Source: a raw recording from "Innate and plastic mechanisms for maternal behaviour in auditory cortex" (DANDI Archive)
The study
Mouse pups away from the nest emit ultrasonic distress calls, and virgin females can learn to retrieve them while co-housed with a mother and litter. The authors imaged calcium in excitatory or inhibitory neurons of the auditory cortex of female mice during pure tones, recorded pup calls and calls morphed in tempo.

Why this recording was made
It is one of many made to compare responses across sounds, cell types and pup experience; it was not chosen for what it shows and may be uneventful. It shows the left auditory cortex, in vivo, of mouse EV104 (genotype listed as C57BL/6), a pup-experienced, co-housed virgin. Two-photon imaging of a calcium indicator (type not recorded) in inhibitory neurons; a cell brightens as calcium rises with firing. Prototypical calls, those with the most common interval between syllables, were played; sound times are not stored. One grey panel, 228 frames, 0 to 58.11 s, about 0.26 s apart, from raw frames 622-855 of 1220. Each frame is a running mean of 7 frames (1.8 s), so fast changes are blurred; smoothing is 1.3 px and contrast is fixed. Fine flickering grain is photon noise. Motion and bleaching are uncorrected; scale is unrecorded, and the picture may be rotated or mirrored.

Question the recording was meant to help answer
Do inhibitory neurons in the auditory cortex of a pup-experienced virgin change their calcium signal while prototypical pup calls are played, and which ones?

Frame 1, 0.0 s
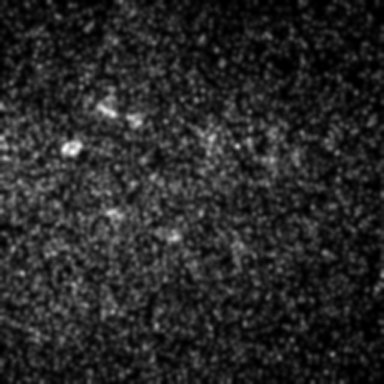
Inhibitory neurons of the auditory cortex make up a minority of its cells, in other work roughly a fifth or less, and they release GABA onto excitatory neurons and onto each other, shaping how strongly and how precisely in time the cortex answers a sound. When one fires, calcium enters through voltage-gated channels, binds the indicator and brightens the cell; the calcium is then pumped out over a second or so, so the signal reports recent firing rather than single spikes. In other studies, living with pups shifts the balance of inhibition and excitation evoked by pup calls, and this experiment asks which inhibitory cells in a co-housed virgin respond to prototypical calls.

At this moment most of the labelled network is dim, which fits low firing, weak indicator expression or both. One neuron stands out as a compact bright ring with a darker centre, probably cytoplasmic indicator excluded from the nucleus. Nearby, an elongated streak and a small irregular patch may be parts of two other cells or their dendrites cut by the focal plane, and a few fainter patches lie deeper in the diffuse neuropil glow. A single frame cannot separate active cells from strongly expressing ones; only changes over time will.

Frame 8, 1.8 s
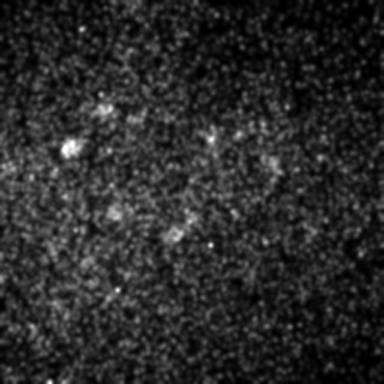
No clear call-like response runs through the inhibitory network here. The brightest neuron keeps its high signal throughout, which fits steady firing, strong indicator expression or both. Its darker centre fills in by about 1 s, so the nuclear-exclusion reading now rests on weaker evidence: a slight focal shift or photon noise could make or hide the ring.

The neighbouring streak and patch dim gradually in the second half of the interval. The paired patches lower in the field hold or become slightly clearer, as do two faint ones across the field. Falling calcium in some cells and rising calcium in others could do this, but so could tissue moving a little in depth, and the changes are close to the noise.

The faint patches do recur at the same places once the averaging window has almost entirely renewed, so they are probably real cell bodies or processes with low resting signal. The sharp isolated points are probably single-frame noise held by the averaging, not cells.

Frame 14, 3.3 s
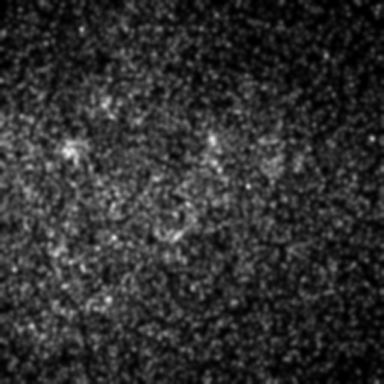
Most of the visible inhibitory cells lose signal together while the neuropil around them brightens, so their cell bodies and the surrounding axons and dendrites change in opposite directions. From about 2.3 s the brightest neuron, the neuron above it, the small neighbour and the rounded body all dim, and the wedge-shaped body is weaker too. Over the same second the diffuse glow rises by roughly 15% across nearly the whole field, not only beside the bright neuron. The streak-like cell across the field does not join the fall, and a thin vertical strand appears below it, probably a dendrite.

A small change in imaging depth could do this, because somata leave focus while finer processes enter it, and part of the loss is simply lower contrast against a brighter surround. Real activity is also possible: inhibitory cells suppress one another, so axons and dendrites could be active while these somata quieten. The ragged outlines do not decide between them, because photon noise can redraw cells this dim, and the field barely moves sideways. No cell can yet be called call-responsive.

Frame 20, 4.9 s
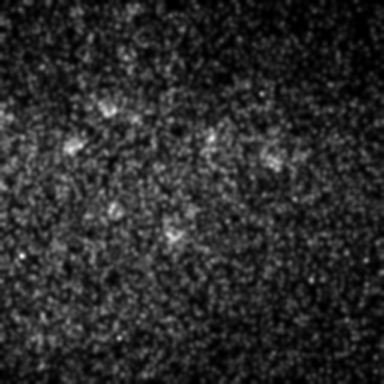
The neuropil returns toward its starting level while the inhibitory cells recover unevenly, so this is neither a simple refocusing nor a call response. The diffuse glow falls through the interval. The neuron above the brightest one and the rounded body regain some signal, and the wedge-shaped body strengthens slightly. The brightest neuron does not: against its surroundings it is at its weakest near 4.6 s, although its outline looks more compact. The streak-like cell across the field is bright near 4 s, and a broader pale cell beyond it also gains a little.

If the plane alone had drifted back, the brightest neuron should have recovered with the rest. Either a tilted plane returned first to some cells, or its calcium really is lower for a second or two, as it would be if it fired less. The changes are only two to three times the photon noise for any one cell. The rounded body is probably another inhibitory soma, and the neuron above the brightest one is still worth following.

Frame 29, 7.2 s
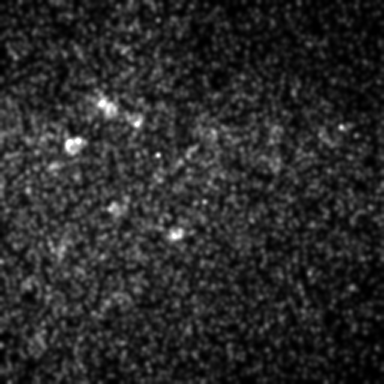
The inhibitory cells regain their signal together, and a real brain movement accompanies it, so the recovery is weak evidence of a call response. From about 5.6 s the whole field sits displaced sideways by a small step, about a tenth of the brightest neuron's width. The brightest neuron brightens again by about a third and shows its ring around a darker centre, which modestly supports a nucleus that excludes indicator. The neuron above it, the rounded body and the wedge-shaped body brighten too, the last two peaking near 6.1 to 6.4 s.

The small neighbour gains most, roughly doubling by 7 s; its later rise is just over twice the noise. The neuron above it changes outline by more than photon noise explains, so displacement contributes there. Meanwhile the streak-like cell across the field falls nearly to the level of the neuropil by about 7 s, the opposite of the rest. A tilted plane could give some cells and take others, but selective firing in the small neighbour and falling calcium in the streak-like cell remain possible. An oblique process between them is too faint to judge.

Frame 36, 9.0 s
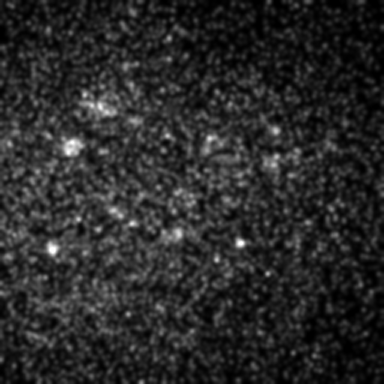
Two inhibitory cells brighten sharply and almost together, the clearest calcium-like event so far. From about 7.7 s the cell below the brightest neuron rises roughly fourfold over its surroundings, from a faint patch to a compact body. A small body beyond the wedge-shaped one, hardly visible before, follows the same course within about half a second. Both build over more than one video frame and exceed the photon noise several times over. The brightest neuron and the neuropil stay level, so the gain is not field-wide.

A shared input or a call could have driven both cells, which lie far apart. The field is settling from its sideways shift as they rise, so entry into the plane is not fully excluded. However, neither cell was this bright in the opening seconds, when the field was at the same sideways position. The neuron above the brightest one, the small neighbour and the rounded body dim from about 8 s. Inhibition between interneurons could produce such opposite changes, but these losses are close to the noise. Without sound times, no call can be named as the cause.

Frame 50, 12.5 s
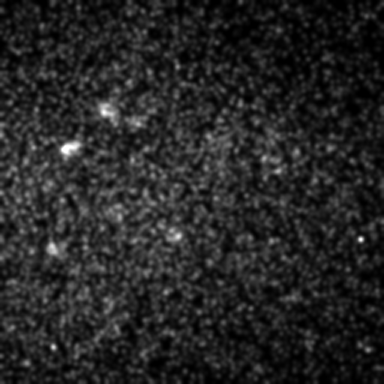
The two inhibitory cells that lit up near 8 s now part ways, as two neurons with different firing after a shared start would. The cell below the brightest neuron stays high and declines only slowly, still bright at 12.5 s. The small body beyond the wedge-shaped one peaks near 9.5 s and is back to its faint level by about 12 s. One noisy raw frame inflates its peak and makes the drop near 9.7 s look abrupt, but the signal stays raised for a further second, so a brief calcium rise is still likely. The field holds its sideways position and the brightest neuron is steady through all of this, which argues against the plane simply leaving one of them.

The rounded body also rises, clearest near 10.5 to 11.5 s at about three times the noise, and fades by 12.5 s. The wedge-shaped body shows a smaller rise and fall, while the neuron above the brightest one gains signal and keeps it. Joint firing could do this, but the timings differ and the smaller changes could be noise. Cells across the field fade.

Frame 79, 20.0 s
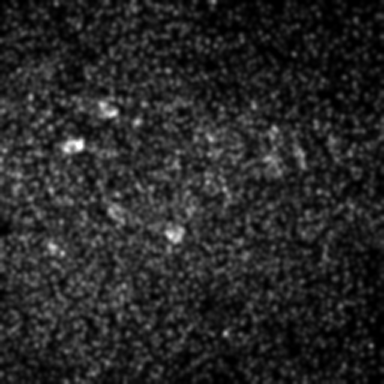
The cell below the brightest neuron completes a long calcium-like rise: it stays bright to about 14 s, then fades over two to three seconds. A second, smaller rise follows between about 18.5 and 20 s. A slow fall after a fast rise suits sustained firing followed by calcium clearance, and the brightest neuron does not fall with it, so a plane leaving all cells is unlikely.

The other inhibitory cells vary mostly within the noise. The brightest neuron gains modestly to about 17 s, then returns; its ring is clear from 15.1 to 17.4 s, longer than the averaging window, so its dark centre is probably a real nucleus. The neuron above it is bright to about 14.5 s, weak near 17 s and brighter near 18.7 s. Its outline changes more than noise predicts around 13 to 14 s, so movement or a process crossing the plane may contribute there. The wedge-shaped body's point-like peak from 15.1 to 16.4 s is single-frame noise, but the body itself ends somewhat brighter by 20 s. Thin processes across the field are too faint to interpret.

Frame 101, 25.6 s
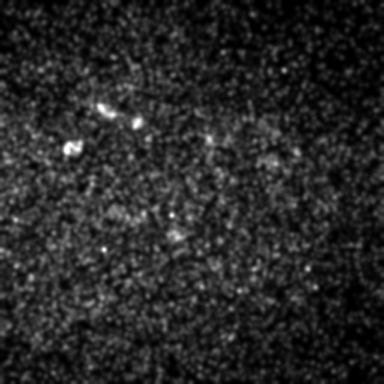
The small neighbour shows a gradual rise that fits calcium building up in one inhibitory cell, though it cannot be tied to a call. It stays faint until about 22.8 s, then more than doubles by 25.6 s as a compact spot in the same place, about three times the noise and longer than one averaging window. The brightest neuron sags slightly meanwhile and the neuropil is flat, so the gain is not field-wide. The neuron above the brightest one also gains late in the interval, but by an amount near the noise, so shared firing or a small depth change could lie behind both.

The rounded body follows a different course: it rises to a modest peak near 23.5 s, just over twice the noise, and falls by 25.6 s. A brief transient is possible, but the event is close to the averaging window and too weak to separate from noise; its two-spot look carries no information at this light level. The wedge-shaped body is bright near 20 to 21.5 s and weaker afterwards, and the cell below the brightest neuron sinks to its faint level, so the network shows no joint rise.

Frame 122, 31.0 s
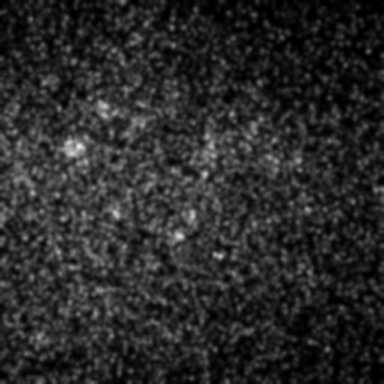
By 31.0 s the inhibitory cells are dimming together, the broadest loss of signal since the one near 3 to 5 s. From about 30.3 s the brightest neuron, the neuron above it, the small neighbour, the rounded body and the wedge-shaped body all fall, as do faint cells across the field, and the neuropil glow begins to rise. The whole field also starts to slip sideways near 31 s, so brain movement is under way, perhaps because the mouse moves. Movement out of plane explains a joint loss most simply, though reduced firing across many inhibitory cells is not excluded.

Before that, the small neighbour falls over about two seconds, from its peak at 25.6 s to its usual level by 27.4 s. With the field steady and the brightest neuron not falling in step, that rise and fall is compatible with a modest calcium transient. The wedge-shaped body gains slightly by about 27 s and holds to 30 s, within the noise. The bright bead beside the brightest neuron, from about 27 to 28.5 s, is a single noisy raw frame held by the averaging, so it is not evidence of a dendrite.

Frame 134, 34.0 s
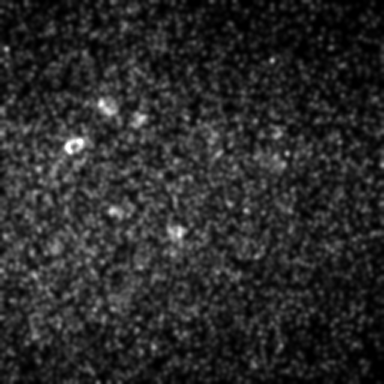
The inhibitory cells reach their dimmest around 31.5 to 32.3 s and then recover, in step with a measurable movement of the brain. The field slips sideways in more than one direction between 31 and 34 s, by up to about an eighth of the brightest neuron's width, and the cells look lower and broader while dim. The neuropil glow stays raised by close to a tenth. Together these favour tissue moving and partly leaving the plane. Movement can also change firing: in other work the auditory cortex is on average less active while mice run (PMC10499203), so some of the loss could be real suppression.

The wedge-shaped body recovers by about 32.3 s, the neuron above the brightest one shortly after, and the rounded body and small neighbour by about 33 s. The brightest neuron is last, still low at 33 s and close to its former level by 34.0 to 34.5 s, with a clear ring. The order could reflect a tilted plane settling unevenly or cells regaining firing at different times; noise blurs it too much to choose. No cell is yet call-responsive.

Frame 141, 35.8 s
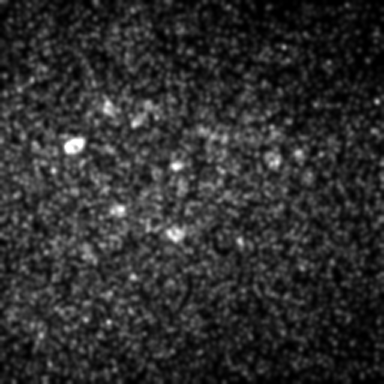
A previously unseen body above the wedge-shaped one brightens strongly, while several faint inhibitory cells gain with it. It begins to rise about 34.5 s and by 35.8 s is a compact bright spot, far above the noise. The wedge-shaped body, the small body beyond it and cells across the field strengthen in the same second, and the neuropil glow rises too. That combination could be a modest joint activation, by sound or by arousal.

Movement is the main rival. The field is still displaced sideways throughout, by about a tenth of the brightest neuron's width, so a slightly different slice of tissue may be exposed, and a cell seen only in that slice may simply have entered it. A gain in the neuropil fits either reading.

The brightest neuron is not a calcium candidate here. It finishes recovering by about 34.5 s, to a level it has reached several times before, and then stays flat. Its darker centre shrinks by an amount photon noise can produce. The neuron above it and the small neighbour change little, so the rise is not uniform across the network.

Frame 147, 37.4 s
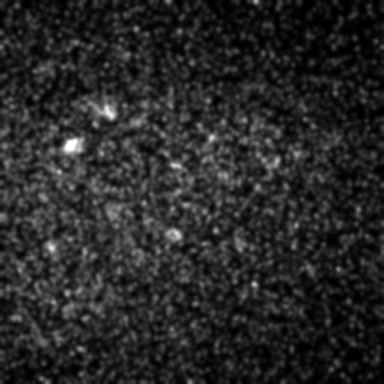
The joint gain reverses as the brain settles, so it cannot be separated from movement. The body above the wedge-shaped one peaks near 36.1 s and loses about a third of its signal by 37 s, and the wedge-shaped body, the rounded body, the cells across the field and the neuropil glow all fall over the same second. A fast rise and a slower fall would suit a calcium transient in that body. But the sideways displacement of the field also disappears between about 35.8 and 37.4 s, so a slice of tissue leaving the plane would follow the same time course.

The brightest neuron hardly changes, dropping only slightly from its plateau, so there is no network-wide silencing. The filling of its dark centre is within the noise. The cell below the brightest neuron runs against the rest: it climbs from a faint patch toward a compact body from about 36.5 s while its neighbours fade. It brightened before, near 8 and 19 s, in the same place, so another bout of firing there is plausible, though here its rise also overlaps the settling of the field.

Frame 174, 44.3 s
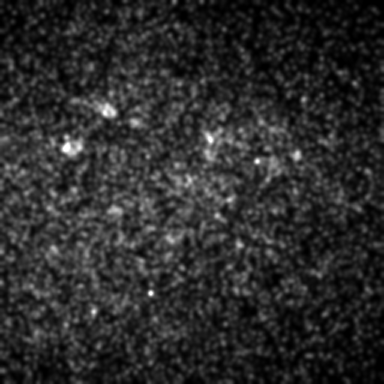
The cell below the brightest neuron has another sustained bright phase, while the field is steady. It climbs to a peak near 40 s, stays high to about 41.3 s and fades over the next second or two. This is the same cell that brightened near 8 and 19 s, and its repeated rises in one place, each longer than the averaging window, fit a neuron firing in bouts. The brightest neuron stays level throughout, so the plane is not simply coming and going.

Other inhibitory cells change less. The small body beyond the wedge-shaped one, the partner of the 8 s event, shows a smaller rise near 42 to 43.5 s. The neuron above the brightest one is bright near 38 to 39 s, with an oblique extension that recurs on the same side and is probably a dendrite. The wedge-shaped body is bright near 39 s and weak by 44.3 s.

By 44.3 s the small body across the field brightens together with the strand below it, and a spot farther across begins to rise, with slightly stronger neuropil glow there. With no measurable sideways shift, local activity in these cells is the simpler reading, though modest in size.

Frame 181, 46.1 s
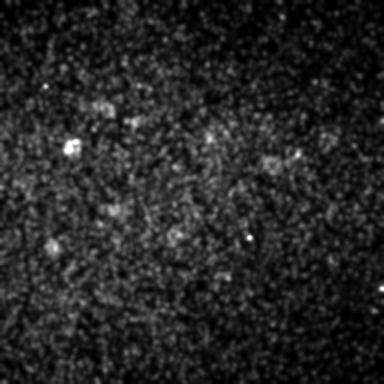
Three inhibitory cells well apart from one another are bright within about a second, and the field does not shift measurably. A small spot far across the field peaks near 45 s and the cell below the brightest neuron near 45.5 s, both at more than four times the noise. The small body across the field, near its peak from 44.3 s, weakens by 46.1 s as the strand below it fades. That strand is probably its dendrite, so the two-part cell of the previous interval is most likely one soma with a process.

A shared input, a call or a change in arousal could recruit such a subset, while depth change alone would more likely touch the brighter cells as well. The brightest neuron does not rise, and the wedge-shaped and rounded bodies stay weak, so only part of the network takes part. With no sound times the cause is unknown, and chance overlap of three separately active cells is possible.

The neuron above the brightest one is dimmer by 46 s and loses its oblique extension. Faint rounded profiles elsewhere are too weak to call cells.

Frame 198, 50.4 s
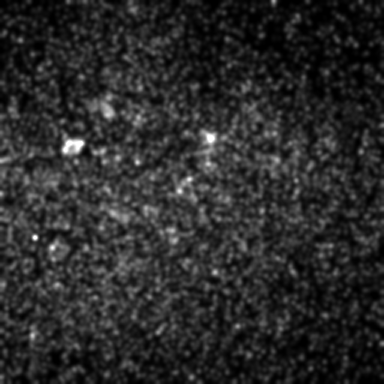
The small body across the field brightens abruptly at about 50.2 s, roughly doubling within a second, which is the strongest new change in this interval. It grows from a faint spot in the same place, the field does not shift measurably, and the brightest neuron stays near its usual level. A strand below it and a beaded oblique process nearby appear at the same time, and the neuropil glow rises slightly. Soma and dendrites filling with calcium together would look like this; a change in depth that exposes the branches is possible but has no other sign here.

Before that the network is quieter. The cell below the brightest neuron drops by about half from 46.1 to 46.8 s and then stays faint, completing its bout; its ring-like look at 50.4 s is within the noise. The spot farther across the field fades by about 46.8 s. The wedge-shaped body is at its weakest near 46.5 to 47.3 s, recovers by about 48.7 s and weakens again, while the rounded body and the small neighbour are modestly bright near 47 to 49 s. These last changes are small and need no joint cause.

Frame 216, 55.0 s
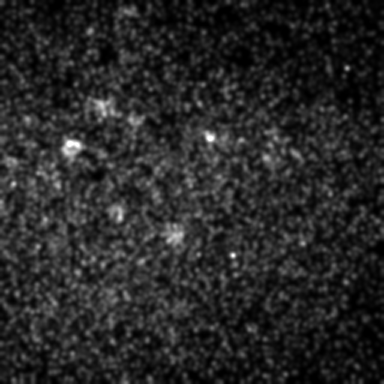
The small body across the field behaves like an inhibitory cell after a burst of firing: its signal peaks near 51 s, stays high for about a second, then falls by about a third and levels off by 55 s, still above its earlier resting level. The strand below it is clearest near the peak and fades sooner than the body, as calcium often does in thin dendrites. The tapered outline becomes a round spot over the same time, but that change is within what photon noise and a fading dendrite would give. The field shows no sideways shift around the peak, so this is a better calcium candidate than any cell that changed while the field was displaced.

The rest of the network does not follow it. The brightest neuron dips slightly near 53 s and recovers by 55 s. The wedge-shaped body strengthens by about 52 s and keeps its level, while the rounded body and the small neighbour vary within the noise. The cell below the brightest neuron rises only slightly near 51 s and then fades. One cell is therefore active while its neighbours are not, and its link to a call stays unknown.

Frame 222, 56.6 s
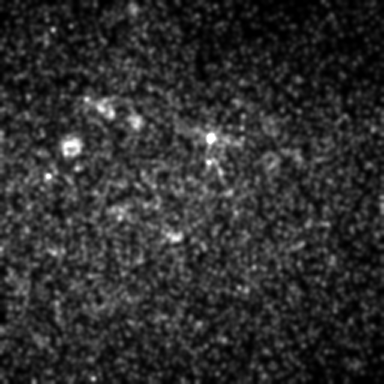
The small body across the field starts a second rise on top of the first, and the small neighbour begins to brighten too. From about 55.5 s the body gains steadily in place. Faint bands on either side of it strengthen, and thin strands show below it, so it is probably a small soma, or a branch point, with its dendrites. Calcium rising through the cell would reveal body and branches together. The neuropil glow across this part of the field also rises by about a tenth by 56.3 s, so local axons and dendrites may be active, or a slight change in depth may expose them. The field itself barely moves sideways.

The small neighbour, far from that body, climbs from its usual level from about 55.5 s and is nearly twice as bright by 56.6 s. The brightest neuron gains only slightly. Two cells rising with the neuropil could reflect a shared drive such as a sound or arousal, but this is a small part of the network. The bead below the brightening body appears in one step at 56.1 s, so it is single-frame noise rather than a bouton.

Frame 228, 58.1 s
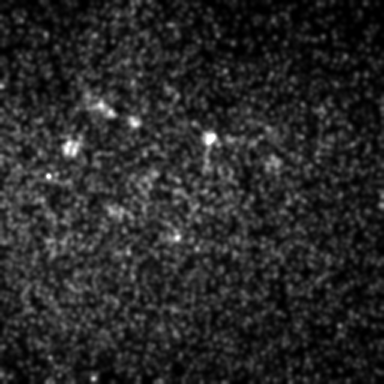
The recording ends with two inhibitory cells clearly raised. The small body across the field reaches its highest signal from about 57.3 s and stays bright and in place to 58.1 s, well beyond one averaging window. Its side bands weaken while a strand directly below stays visible, probably a dendrite; calcium can clear sooner from thin branches, and a slight tilt of the plane could also separate them. The bead vanishes one averaging window after its abrupt onset, which confirms noise.

The small neighbour reaches its brightest level of the recording near 57.3 s, more than four times the noise above its usual signal, then falls partway by 58.1 s. It has a compact outline in its usual place and the field hardly shifts, so it is as plausible a calcium rise as the one near 25 s. The brightest neuron and the neuron above it decline only a little, and the wedge-shaped body is weak.

These two cells could share an input or be active independently. They are a selective change, not a network-wide one, and with no sound times no inhibitory cell here can be called call-responsive or unresponsive.

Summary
Inhibitory neurons of the auditory cortex release GABA onto excitatory cells and onto each other, setting the strength and timing of responses to sound. Firing admits calcium, which brightens the indicator. Here a sparse set of cells holds its places through 58 s. Most of them, including the brightest neuron, vary little more than photon noise predicts, apart from two phases in which nearly all dim together while the neuropil brightens: about 2.5 to 5 s and 30.5 to 34 s. The second comes with a sideways slip of the brain, so movement out of the plane explains it best; the first has almost no slip and is less certain.

Against that background a few cells change singly, by several times the noise. The cell below the brightest neuron is bright from about 8 to 14 s and again near 19, 37 to 41 and 45 s. A small body beyond the wedge-shaped one rises with it near 8 s and fades by 12 s. A body above the wedge-shaped one appears near 36 s, but only while the field is displaced. A spot far across the field peaks near 45 s. The small body across the field jumps at 50.2 s and rises again from 55.5 s, and the small neighbour rises near 25 s and most strongly near 57 s.

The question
Partly answered for calcium, not for calls. Some inhibitory cells do change their signal while the calls are played, and these are a minority, not the network as a whole. The best candidates are the small body across the field (50.2 s to the end), the cell below the brightest neuron (several bouts) and its partner near 8 s, because they exceed the noise and their main rises come with little or no shift of the field. The small neighbour near 57 s and the far spot near 45 s are next. The body near 36 s is ambiguous. Sound times are missing, so none can be called responsive or unresponsive, and unmeasured depth changes, behaviour and arousal remain alternatives. Small or brief responses in the other cells would be hidden by the averaging and noise.

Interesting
1. The small body across the field brightens in two steps, at 50.2 s and from 55.5 s, with strands beside or below it that are probably dendrites. Calcium may be rising in soma and dendrites together. Confidence that it is a real structure is high, in a calcium rise moderate. A calcium-insensitive red label imaged alongside would exclude a depth change.

2. The cell below the brightest neuron is bright in separate bouts, one lasting about six seconds, and shares its first onset with a distant small body. It may fire in bouts driven by calls, movement or arousal, with a common input to both cells. Confidence in the bouts is high, in shared drive low. Unaveraged traces aligned to sound, running and pupil size would test this.

3. Many cells dim together near 31 s as the brain slips sideways and the neuropil brightens. Movement out of the plane is the likely cause, but auditory cortex is on average less active during running in other work (PMC10499203), so true suppression may contribute. Confidence in movement is high, in suppression low. Treadmill speed and depth-corrected imaging would separate them.

4. The brightest neuron keeps a high signal outside the two dim phases. It could be tonically active, since parvalbumin and VIP cells fire at high spontaneous rates in barrel cortex (PMC4850419), or simply a strong expresser. Confidence in tonic firing is low. Targeted cell-attached recording and later staining for cell type would distinguish them.

